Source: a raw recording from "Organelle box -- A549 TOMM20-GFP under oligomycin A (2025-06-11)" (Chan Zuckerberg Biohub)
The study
Live A549 human lung adenocarcinoma cells, with TOMM20 (mitochondrial outer membrane) endogenously GFP-tagged, were given oligomycin A (0.5 or 5 µM), which blocks mitochondrial ATP synthase, or DMSO vehicle. Filming started about 3 h or 21 h after treatment, with nine fields per condition.

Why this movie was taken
It is one field of the uninfected DMSO control given 21 h before the first frame, for comparison with oligomycin-treated wells. It was not chosen for any event and may be uneventful. Panels: top left, TOMM20-GFP; top right, brightfield, one plane; bottom left, nuclear stain (DAPI channel); bottom right, merge, GFP green and nuclear stain magenta. Only 3 frames, at 21, 22 and 23 h after treatment; cells can move, divide or detach unseen between them. Spinning-disk confocal, 0.349 µm per pixel. GFP is a maximum projection that may not span the cells' whole depth. Fluorescence is reduced in size, with fixed contrast and gamma 0.7; the brightest parts can saturate. Bleaching, drift and focus are uncorrected. Fields of one well may overlap and are not independent replicates.

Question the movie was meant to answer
In vehicle-treated cells, how are mitochondria shaped and distributed, and do they, the nuclei or the cells change over these three time points?

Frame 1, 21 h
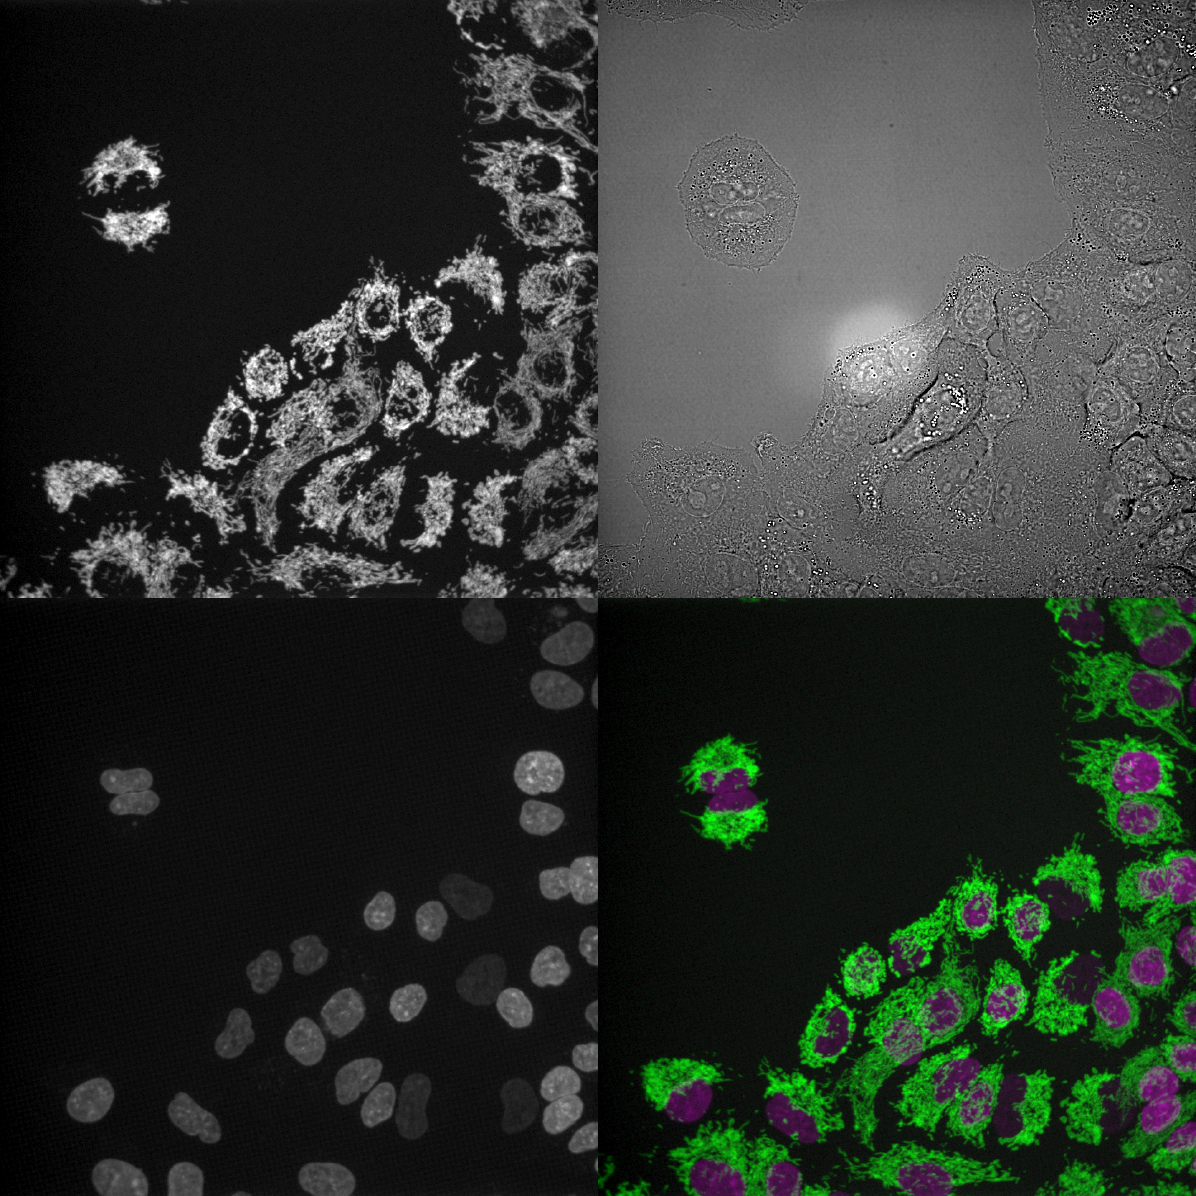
A549 cells make ATP from both glycolysis and oxidative phosphorylation. Their mitochondria are tubules that move on microtubules and continually fuse and divide, and TOMM20-GFP, a subunit of the outer-membrane import complex, outlines them whatever their membrane potential. Oligomycin blocks ATP synthase, which in other work can raise membrane potential and often shifts networks toward fragments (PMC11089353 for fragmentation). This well received only vehicle, so it shows the baseline for judging that shift.

At 21 h the cells form a spread epithelial sheet with a free edge. Mitochondria crowd around each nucleus, often on one side, and become sparse in the thin outer cytoplasm that brightfield reveals beyond them. Their shape already varies without drug: some cells hold long, fine filaments, while others, including several at the edge, hold shorter rods and dense clumps. Short mitochondria alone therefore would not indicate oligomycin.

Nuclei are mostly smooth and oval, with no condensed mitotic chromosomes evident. A few are large and faint, perhaps from differences in DNA density, dye uptake or depth. One isolated, flattened island holds two abutting nuclei inside a single outline, with mitochondria capping their outer sides. The two nuclei match in size and in total stain, as sisters would. They could share one cell that failed to split, or belong to two daughters still pressed together; the shared outline cannot decide.

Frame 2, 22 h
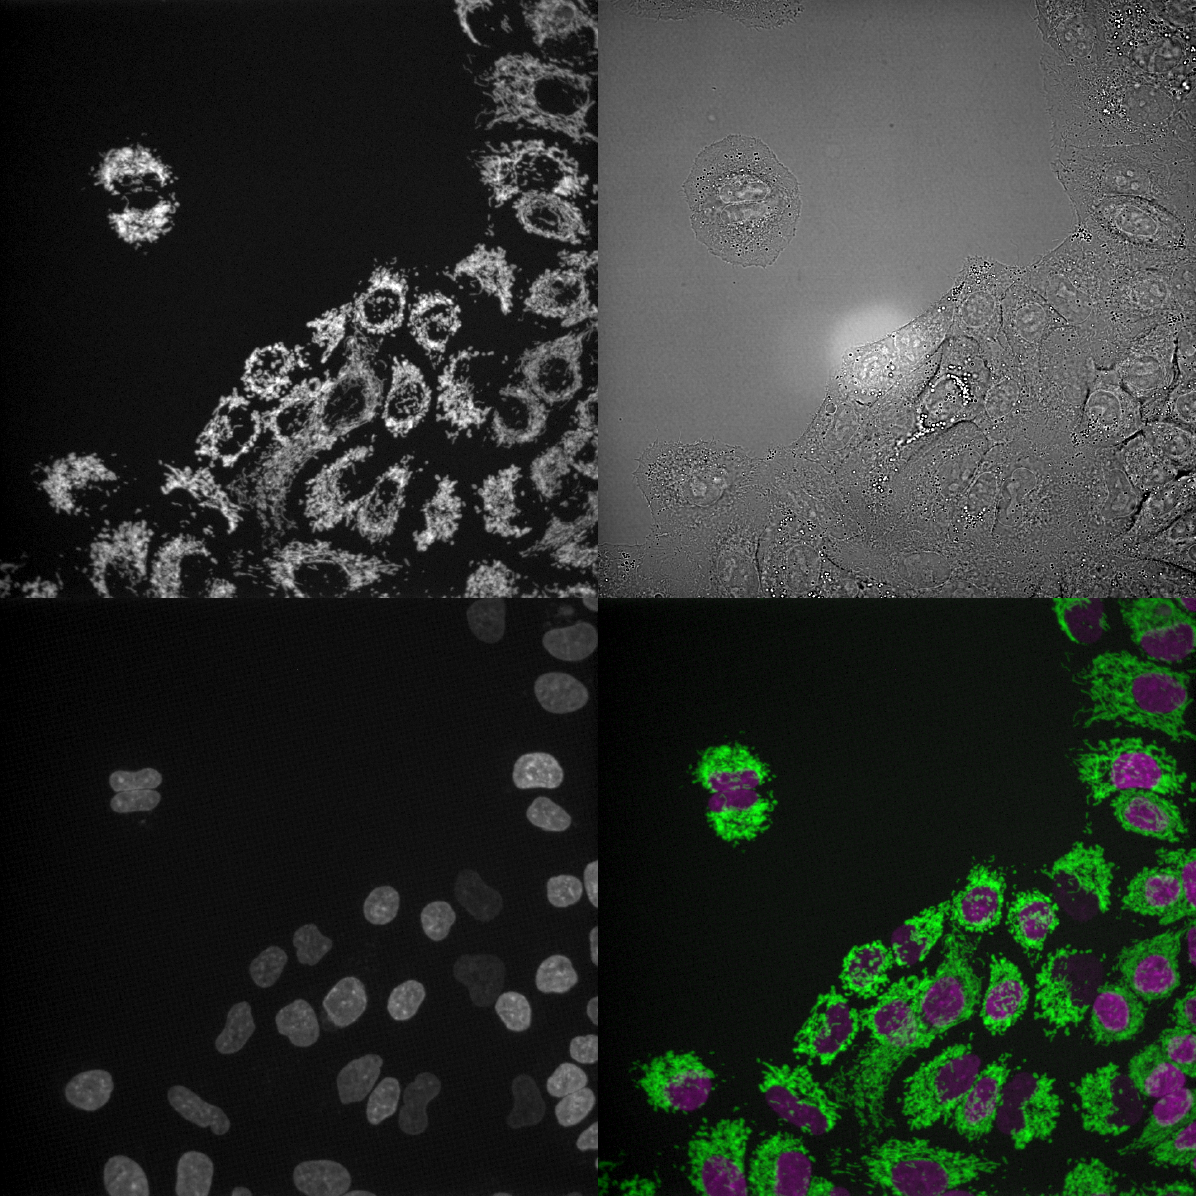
Mitochondria are shortening and drawing in toward the nuclei in many cells, even without oligomycin. Near the edge, cells that sent filaments out into the thin lamella now hold shorter pieces closer to the nucleus. The isolated island loses most of its fine mitochondrial spikes, and its two caps contract by about 1 µm while its outer margin stays put. Fission outpacing fusion, with less outward transport along microtubules, is the likely process, perhaps because of imaging light or the stage environment; a slight focus change could contribute. Some cells deeper in the sheet keep fine filaments, so the response is uneven.

The elongated cell inside the edge has partly flattened, losing the sharp brightfield borders along its tapering tail while keeping some around its nucleus. Its parallel mitochondrial bundle has loosened into a broader, more broken field, probably as its microtubules rearranged with the new shape. A neighbour behind a bend in the free edge does the opposite: it thickens into a sharply bordered oval with its mitochondria coiled around the nucleus.

The isolated island's nuclei still abut, now more nearly parallel. No boundary between two cells can be traced out to the margin, but one brightfield plane could miss it, so one binucleate cell or two daughters remains open. Several of the faint nuclei are more indented, but none has condensed for mitosis, and the sheet's edge has barely moved.

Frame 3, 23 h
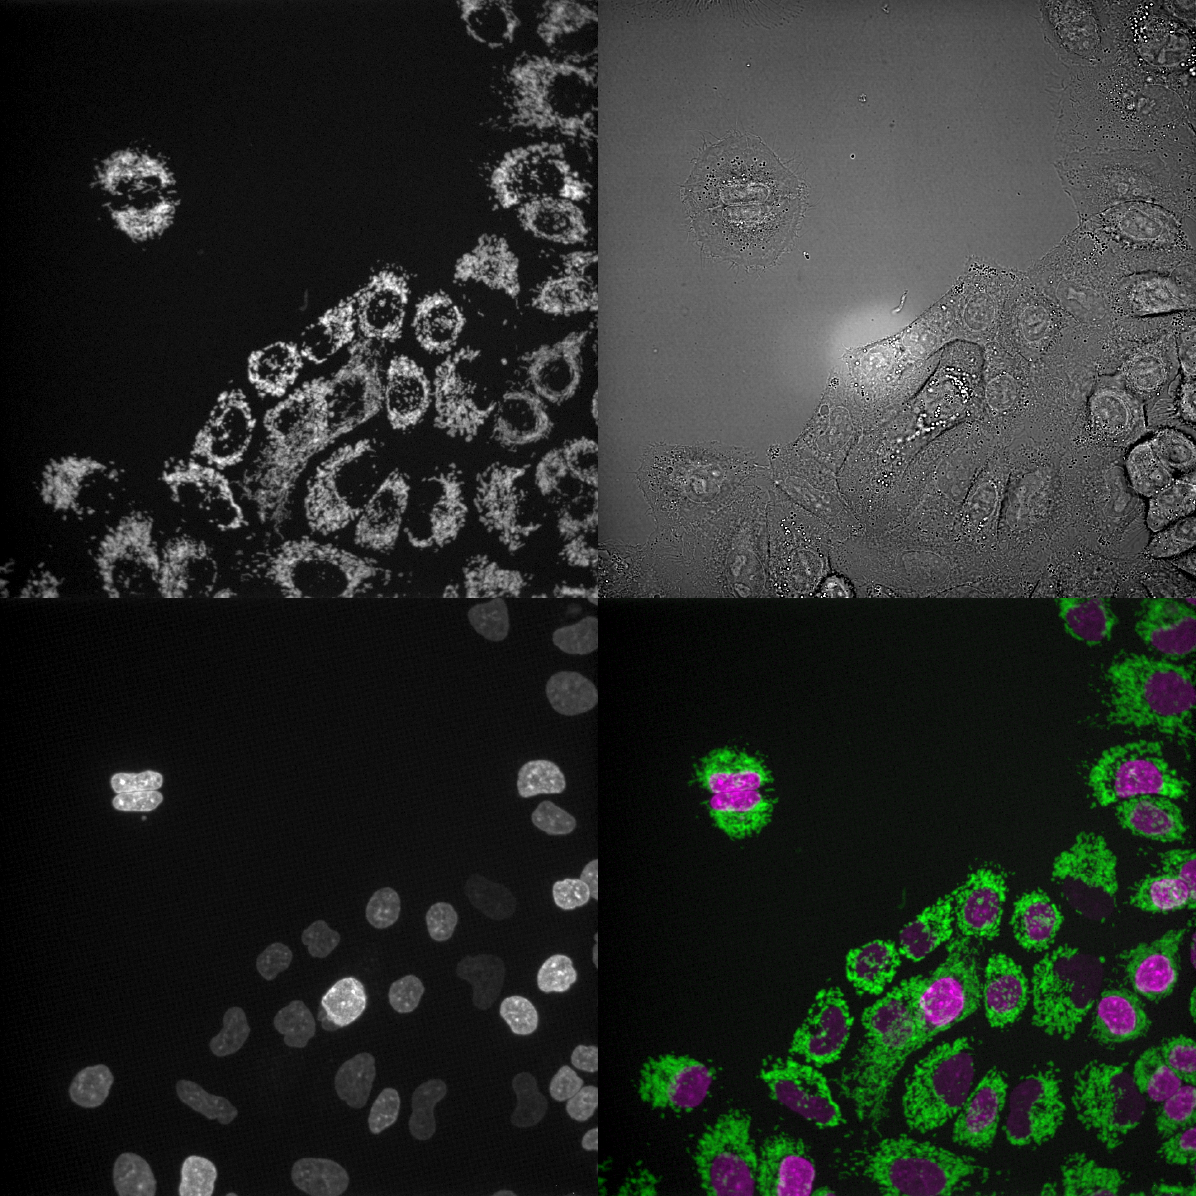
Some cells have accumulated much more nuclear dye, about 1.6- to 3-fold in an hour, while neighbours stay the same or dim by up to about 30%, so an illumination change cannot explain it. Both nuclei of the isolated island triple together, as does the nucleus of the elongated cell inside the edge. Their areas hardly change and no mitotic chromosomes form, so added dye is more likely than condensation. In other work about 6% of A549 cells strongly exclude Hoechst and are rich in the ATP-driven pump ABCG2 (PMC6000669); the brightening cells may be pumping less or leaking more, though the movie cannot tell which.

The matched rise in the paired nuclei would fit a shared cytoplasm, but also two sisters with the same pumps and membranes. Brightfield now shows a thin line running from the cleft between the nuclei toward the island's margin, as a contact between two cells would. This favours two closely joined daughters, although a surface fold could look similar. Fine fibres now fringe the island, either new protrusions or a slightly lower focal plane revealing them.

Mitochondria have shortened and withdrawn further, now including cells that kept filaments at 22 h, such as the spread cell low in the sheet. A few deep cells still keep filaments looped around the nucleus, and two of these have brightened nuclei, so dye gain and fragmentation are not tightly coupled. Fission still seems to outpace fusion, so the vehicle baseline is itself drifting; light or dye stress is possible, and focus may contribute. Some crowded cells deep in the sheet look rounder, but the free edge is nearly stationary.

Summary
A549 mitochondria constantly fuse, divide and travel on microtubules, so TOMM20-GFP shows the balance of these processes in each cell. At 21 h, cells in the vehicle-treated sheet kept mitochondria around or to one side of their nuclei. Some held long filaments, others rods and clumps. By 22 h many networks had shortened and drawn in from the thin outer cytoplasm, and by 23 h rods and dots prevailed, although a few deep cells still kept filaments looped around the nucleus. Fission probably outpaced fusion while outward transport weakened; focus change or bleaching may exaggerate the shift.

The elongated cell inside the edge partly flattened by 22 h, and its mitochondrial bundle loosened, while another cell near the edge thickened. The isolated island kept two abutting nuclei while its two mitochondrial caps contracted from about 17 to 14 µm around their shared centre. At 23 h its nuclei, and those of several sheet cells, gained up to threefold more dye without forming mitotic chromosomes, and a line appeared from the cleft between the paired nuclei toward the margin. The free edge barely moved, some crowded cells rounded, and no division was seen, though events between frames could be missed.

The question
The movie answers partly. Mitochondria in vehicle-treated cells are perinuclear, often one-sided, and range from filaments to rods and clumps (21 h). They do not stay constant: they shorten and withdraw by 22 h and further by 23 h. Most nuclei keep their size, though the isolated pair loses about 13% of its area over the two hours. Some faint nuclei become indented by 22 h, and a subset brightens at 23 h. Cells change shape locally, but the sheet holds its position.

Two other fields of this well, and a vehicle field filmed from only 3 h, show the same shortening, withdrawal and patchy brightening. The drift therefore follows the hours of filming rather than 21 h in vehicle. Light, dye, stage conditions and focus still cannot be separated. Oligomycin wells should be compared with vehicle at matched filming times, and this field cannot show an oligomycin effect.

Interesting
First, mitochondria shorten and withdraw without ATP synthase inhibition. In other cells, prolonged blue light fragments mitochondria through DRP1 (PMC6277708), so light or dye stress may act here. I am fairly confident of the change, but not of its cause. Test it with z-stacks in undyed cells, comparing a single late exposure with repeated imaging, with and without DRP1 knockdown.

Second, nuclear dye differs between neighbours: some nuclei brighten sharply at 23 h, while several large ones stay faint throughout. Two deep cells brighten while keeping filaments, so the two changes are separable. Differing ABCG2 export could explain the dye pattern, or brightening could signal a leaky membrane; this is a guess. Test with an ABCG2 inhibitor, a membrane-impermeant dye, and DNA measurement after fixation.

Third, the isolated nuclei match in size and total stain throughout, which suggests sisters. The line seen at 23 h favours two daughters still pressed together over one binucleate cell, but it could be a fold. A membrane marker, midbody staining, or photoactivating a cytoplasmic protein on one side would distinguish them.

